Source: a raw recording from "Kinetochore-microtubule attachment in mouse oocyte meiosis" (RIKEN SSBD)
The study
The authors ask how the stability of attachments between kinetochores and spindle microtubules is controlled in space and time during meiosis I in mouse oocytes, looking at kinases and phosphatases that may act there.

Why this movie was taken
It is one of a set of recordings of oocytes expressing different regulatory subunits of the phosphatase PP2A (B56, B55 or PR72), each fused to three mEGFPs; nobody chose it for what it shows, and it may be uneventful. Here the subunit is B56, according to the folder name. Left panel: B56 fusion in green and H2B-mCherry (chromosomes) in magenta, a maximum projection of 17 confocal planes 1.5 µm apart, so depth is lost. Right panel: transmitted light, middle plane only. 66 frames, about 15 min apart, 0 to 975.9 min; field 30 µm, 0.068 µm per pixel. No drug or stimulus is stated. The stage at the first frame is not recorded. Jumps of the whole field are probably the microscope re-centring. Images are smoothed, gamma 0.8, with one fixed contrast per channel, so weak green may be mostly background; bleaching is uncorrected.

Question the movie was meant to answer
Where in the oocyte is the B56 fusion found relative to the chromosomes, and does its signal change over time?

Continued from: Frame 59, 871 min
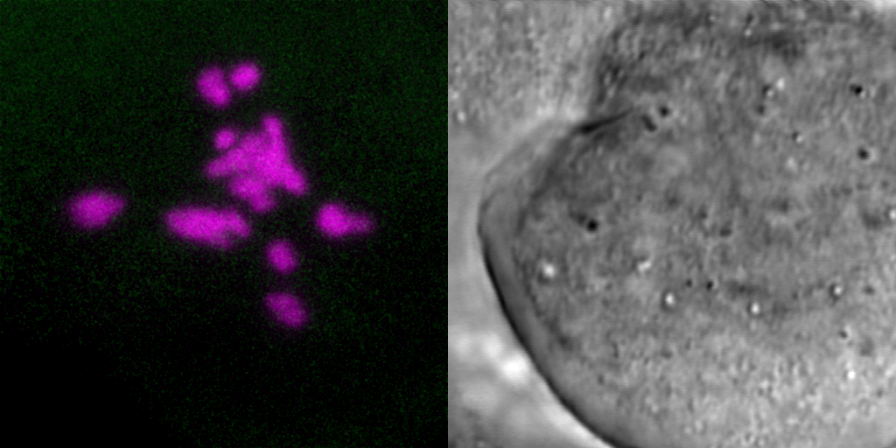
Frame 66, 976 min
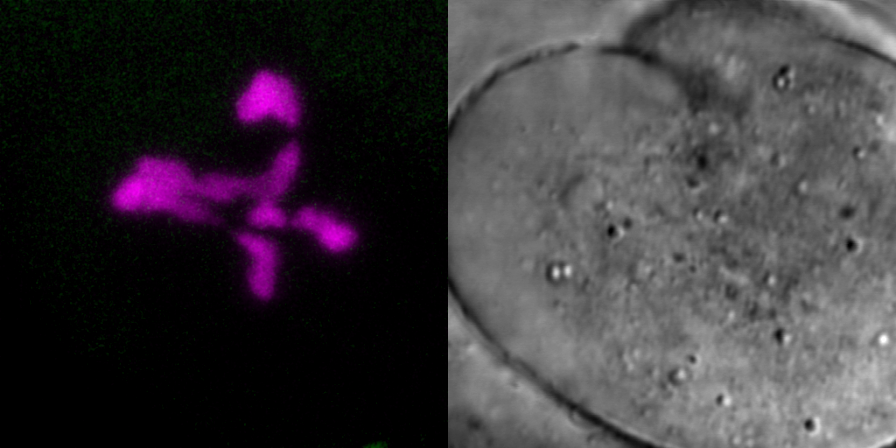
The cell, probably the polar body, seems to leave its prometaphase II-like state through an abnormal, multipolar anaphase-like separation, without first forming a plate. The central mass loosens at 886-901 min, and by 931 min chromatin has gathered into several foci around it. One is a compact cap about 4 µm wide. Another absorbs the lone outlier, then thickens over the next 45 min while the strands behind it shorten. Smooth bridges still cross the centre, as expected if several poles pull poorly resolved chromatids. Sister separation is not resolved, and clumping in a degenerating polar body could look similar.

The cortex changes at the same time: a granule-poor lobe bulges out by 901 min, then broadens, leaving a deep notch on one side. This may be blebbing as a polar body breaks up, or local cortical weakening during failed cytokinesis; no division completes.

B56 marks no midzone between these foci, unlike anaphase I, which suggests no comparable organised microtubule overlap, although bleaching could hide weak B56. A B56 patch appears only at the field edge, away from the chromatin, as before.

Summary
A resuming oocyte must capture its bivalents, correct faulty kinetochore attachments and then part homologues into a polar body. PP2A-B56 is thought to counter Aurora kinases during this correction [PMC7072534]. Here the germinal vesicle was intact at 0 min, keeping the B56 fusion mostly out, and gone by 15 min, when B56 filled its place. Bivalents spread into a hollow ring by 75-105 min, regrouped repeatedly until 255 min, then drew into a thick band by 345 min. Homologues probably began parting by 375 min. B56 appeared between the two sets at 390 min, condensed into a bright 5.5-6 µm disc by 420 min, probably a constricting midzone, and became a solid midbody-like body at 435 min. That body hollowed by 465 min and went out of view at 510-540 min, but a similarly bright body recurred at the cell margin up to 736 min. The followed dyads, probably in a large first polar body, stayed condensed but never formed a plate, scattering and regathering until 871 min. By 976 min their chromatin lay in several bridged foci in a deeply notched cell, either an abnormal division or deterioration. Abscission was never proven.

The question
Partly answered. B56 was excluded from the nucleus at 0 min, diffuse from 15 min, and at most faintly enriched on bivalents at 330-360 min, barely above noise. Two other oocytes with this fusion show clear dots at bivalent ends and later bright B56 on egg dyads, so its absence from kinetochores cannot be concluded here. The clear signal was between separating homologues (390-405 min) and in a body apart from chromatin (435 min, when overlap in projection is excluded), highest at 420-450 min. Its disappearance at 510 min coincides with a shift of the imaged plane, so it is not evidence of B56 loss. The followed dyads showed no clear B56, but being probably polar-body chromosomes they do not report on the egg. Weak signal, fixed contrast, and unlabelled kinetochores and microtubules limit all of this. This is one oocyte.

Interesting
1. B56 on a probable midzone and midbody, later hollowing. PP2A-B56 may help organise anaphase microtubules or cytokinesis. A B56 body between egg and polar body in other oocytes supports the midbody. I am confident of the location between the sets, fairly confident of midbody identity, and less so of remodelling. Co-image tubulin, PRC1, MKLP1 and KIF4A, use B56 mutants that cannot bind its motif-containing partners, and compare with 3mEGFP alone.

2. Dyads that failed to align for over seven hours, then formed multipolar-looking foci without B56 between them. The outline, about 35 µm across, limits the B56 haze as well, so the microscope probably followed the polar body. Why that cell is so large, and whether its chromosomes lack B56 because it inherits too little, is open. Confidence in polar-body identity is moderate. Image the whole oocyte with spindle, kinetochore and viability markers.

3. Separation began from a thick, apparently untightened band, about six hours after envelope breakdown. Two other B56 oocytes separated at about the same time from more stretched bivalents, so timing is not unusual, and tilt may hide stretching here. Extra B56 might still weaken the checkpoint or stabilise attachments early. Confidence is low. Compare uninjected and dose-matched oocytes for MAD2, securin loss and cold-stable microtubules.

